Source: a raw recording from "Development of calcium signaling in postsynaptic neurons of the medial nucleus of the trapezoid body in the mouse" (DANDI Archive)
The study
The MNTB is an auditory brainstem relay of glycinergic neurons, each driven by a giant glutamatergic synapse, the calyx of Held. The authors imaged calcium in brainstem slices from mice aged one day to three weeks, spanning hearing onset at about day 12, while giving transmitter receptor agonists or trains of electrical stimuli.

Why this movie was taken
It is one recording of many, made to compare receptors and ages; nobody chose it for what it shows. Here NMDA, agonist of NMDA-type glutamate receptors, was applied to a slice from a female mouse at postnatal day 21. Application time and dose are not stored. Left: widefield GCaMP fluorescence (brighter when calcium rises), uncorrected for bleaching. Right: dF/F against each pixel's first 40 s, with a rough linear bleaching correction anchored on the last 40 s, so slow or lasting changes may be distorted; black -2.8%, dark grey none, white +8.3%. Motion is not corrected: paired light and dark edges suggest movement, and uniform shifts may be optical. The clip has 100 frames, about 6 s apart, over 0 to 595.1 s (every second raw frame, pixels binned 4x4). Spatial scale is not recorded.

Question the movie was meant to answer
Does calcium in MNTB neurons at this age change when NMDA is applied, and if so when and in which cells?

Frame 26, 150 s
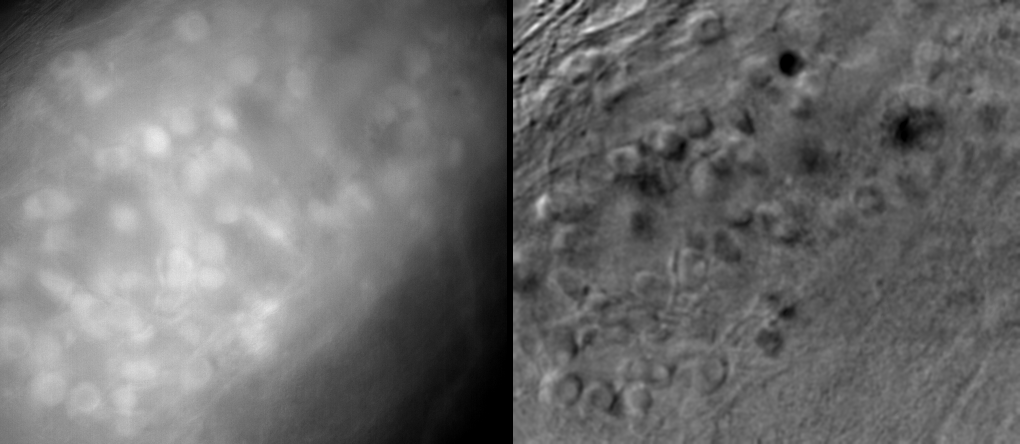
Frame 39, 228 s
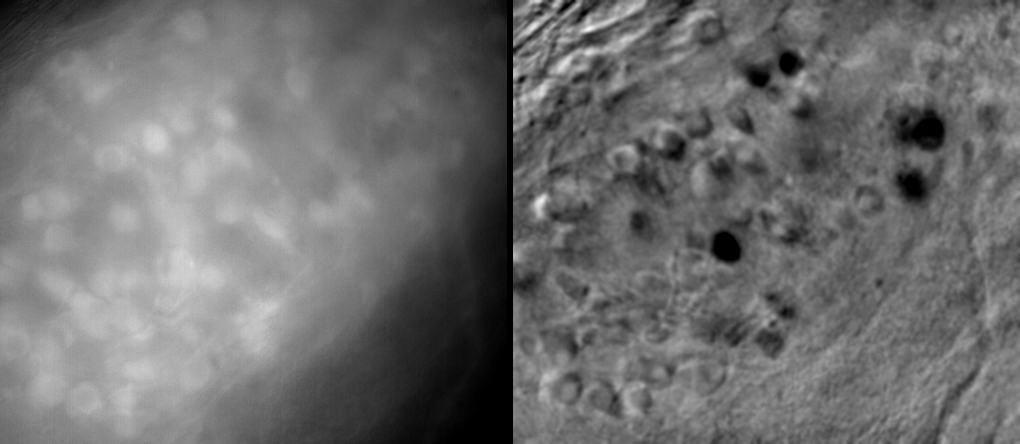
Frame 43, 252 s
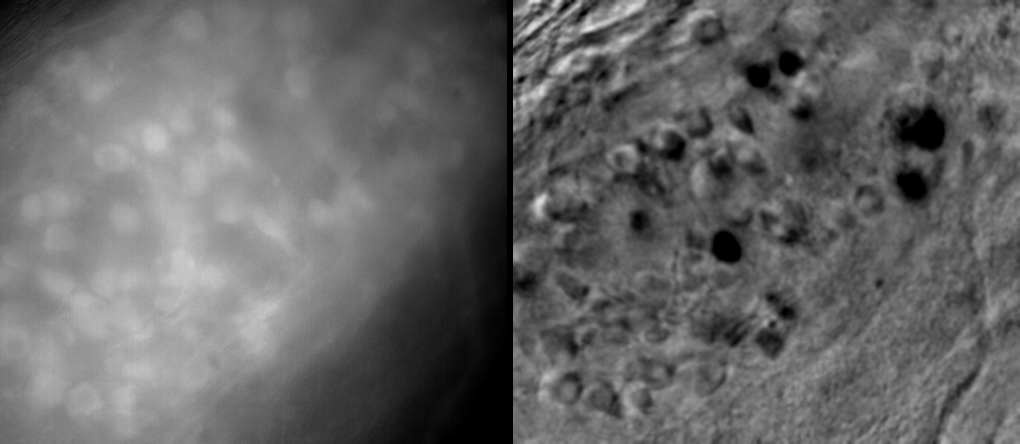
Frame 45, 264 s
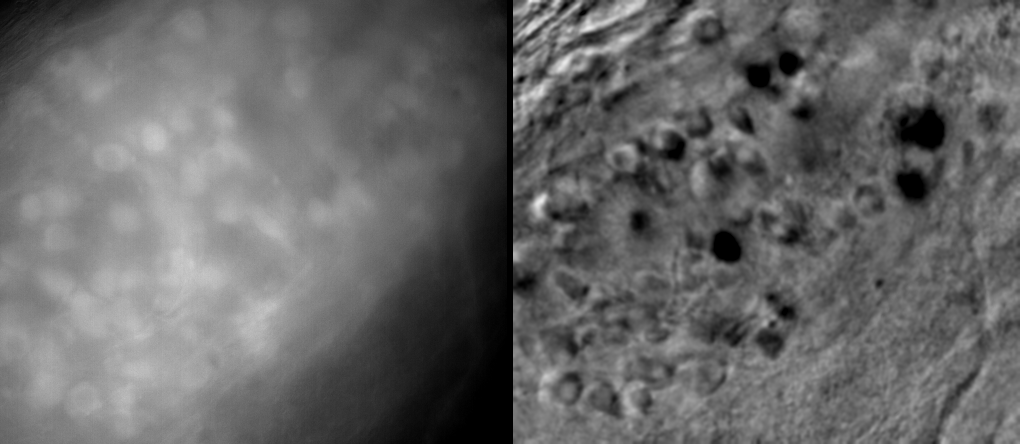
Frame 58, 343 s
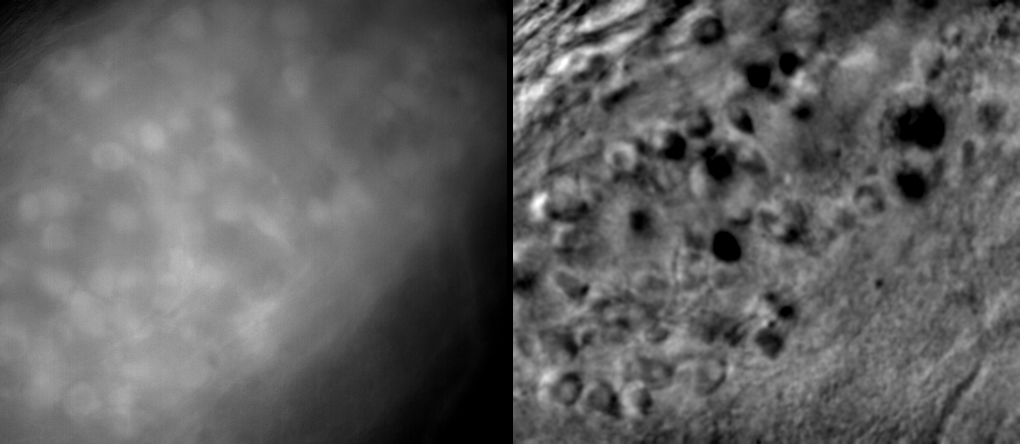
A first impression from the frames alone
Single MNTB neurons lose GCaMP signal abruptly and permanently, one at a time, with no visible calcium surge first. Seen: sharply outlined somata go dark over about 12-30 s at different times (about 126-138, 156-174, 190-240, 277-319, 463-505 and 541-595 s). None recovers, most neighbours persist, and the central soma disappears from raw GCaMP. Established: injured or excitotoxic neurons usually overload with calcium before the membrane fails, which should brighten GCaMP first. Inference: the indicator probably leaks through a failed membrane. The missing surge suggests that these cells were already calcium-saturated, that the surge was shorter than the 6 s sampling, that rupture was mechanical or osmotic, or that acidification quenched the indicator.

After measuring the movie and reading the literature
Single neurons abruptly lose their calcium-indicator glow
In one brain slice from a three-week-old mouse, eleven nerve cells lost their calcium-indicator glow one after another, each starting suddenly and fading within about a minute without a clear brightening first; leakage from dying cells is the likeliest reason but was not tested, and the drug may not be the cause.

First, what could not be tested. No red channel, dye, vehicle or light-only recording was available, and the clip skips every second raw frame. Leakage, death and their trigger are therefore inferences.

What is seen is firm. After drift correction, 11 somata hold a steady or slowly fading contrast, break downward between samples and decay with a time constant of 10-30 s, staying dark until the movie ends. Ten are clean; one (F2) overlaps a dropping neighbour. Onsets run from 71 to 546 s. Twenty-seven hand-marked persisting cells show no step as large, though they were chosen with the map in view. In raw frames the central soma vanishes between frames 26 and 30 while the cell below it stays. Movement, bleaching, display correction and frame skipping cannot produce this loss. Falls are slower than the reader's 12-30 s.

No rise longer than one sample precedes any of the 11. Seven stay within 5% of the coming drop; three have a single high sample, and in one (A2) it is the last before the break. Agonist surges in sibling movies are obvious, but a surge under 6 s or in saturated indicator would be missed.

Loss of GCaMP through a failed membrane is my preferred mechanism at about 65%, because contrast ends at or below surroundings in 9 of 11 and does not return. Several measurements do not help it: no bright halo, no consistent swelling, and no sign that doomed cells were already filled with calcium. Quenching with the protein retained stays possible.

The trigger is open. Nine of 11 onsets fall at or after about 150 s, when responses usually begin in four siblings; two come earlier, or only one if a 0.9% tissue-wide step near 120 s marks drug arrival here. In rec_16244254 one soma empties from 42 s and another at 313 s, but that movie shows no response to date the drug. These early events make NMDA unnecessary for some losses and leave it possible for the rest. The behaviour is clear in 1 of 5 sibling movies and possible in one more.

The source paper, in the parts read, does not mention cells going dark. PMC11232372 (opened) shows calcium-filled and dye-positive dying neurons in acute slices; what is left as new is a single-cell time course in MNTB. This is most likely ordinary slice-neuron death, useful as a caution: if such cells fall inside averaged regions, they would pull small P21 responses downward (inference).

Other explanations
Mechanism rivals:
1. Quenching by acidification, or a calcium fall, with protein retained: about 15-20%. For: darkening with no surge and no halo. Against: no return, and contrast at or below surroundings in 9 of 11.
2. Focus or local movement: about 5%. Against: single-cell steps with stable neighbours after registration.
3. Bleaching or display processing: <2%. Against: sharp kink in raw panel.
Trigger rivals (these overlap leakage and are not ranked firmly):
4. NMDA. For: 9 of 11 onsets are at or after about 150 s. Against: 2 of 11 (71, 129 s) are earlier than the usual 150-200 s response in four siblings; however a 0.9% tissue-wide step at 114-126 s in this movie might mark an earlier arrival, leaving only 1 of 11 clearly before. The 42 s event in rec_16244254 is early too, but that movie has no clear response of its own to date the drug.
5. Blue light. For: repeated exposure. Against: onset as early as 42 s, most cells persist, 100 ms exposures every 3 s (Methods). No light-only control.
6. Slicing injury. For: does not need the drug; known in acute slices (PMC11232372). No direct test here.
A coordinated late wave (three onsets within 9 s) is not supported, p about 0.12.

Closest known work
Nearest opened: PMC11232372 (passages). Acute neonatal mouse cortex slices (P8-12), GCaMP6s plus propidium iodide. Same: slice trauma leaves GCaMP-filled, calcium-overloaded neurons and dye-positive dying cells, mostly near the surface. Differs: depth stacks of cortex; the passages I read do not time one cell's loss of GCaMP. Left as new: only the single-cell time course (onset, tau, no sustained rise) in MNTB, and without the dye test that paper has.
PMC13679670 (opened): the source of these recordings; not discussed in the parts read.
PMC3758302 (not opened, abstract): excitotoxic swelling and blebbing in cortical neurons.
PMC12458178 (not opened, abstract): blue-light damage in mouse cortex.
Loss of fluorescent protein as a death marker is, from memory, established; searches did not retrieve a paper for it, so that is a lead and not a citation.

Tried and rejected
Nuclear filling and brightness as predictors: no difference (p=0.70, 0.16). Pre-drop swelling: inconsistent. Bright halo: none; annuli dim, with at most +0.04% in one outer ring at onset. Clustering: p about 0.12. Riser at (261,192): set aside, its ring includes dropping cell B. Two sibling cells fall without a clear surge, (157,194) in the AMPA movie and (169,245) in the P7 movie, but gradually and keeping contrast; not counted.
Could excerpting have produced it? The clip keeps one in two raw frames, 4x4 binned and 8-bit. That can hide a surge under 6 s and make an onset look sharper; it cannot create a lasting loss in one soma. Widefield projection mixes in haze, which shrinks the drop, blurs it into neighbours (F into F2) and weakens the nuclear test. Trace averaging was within one soma disc only.

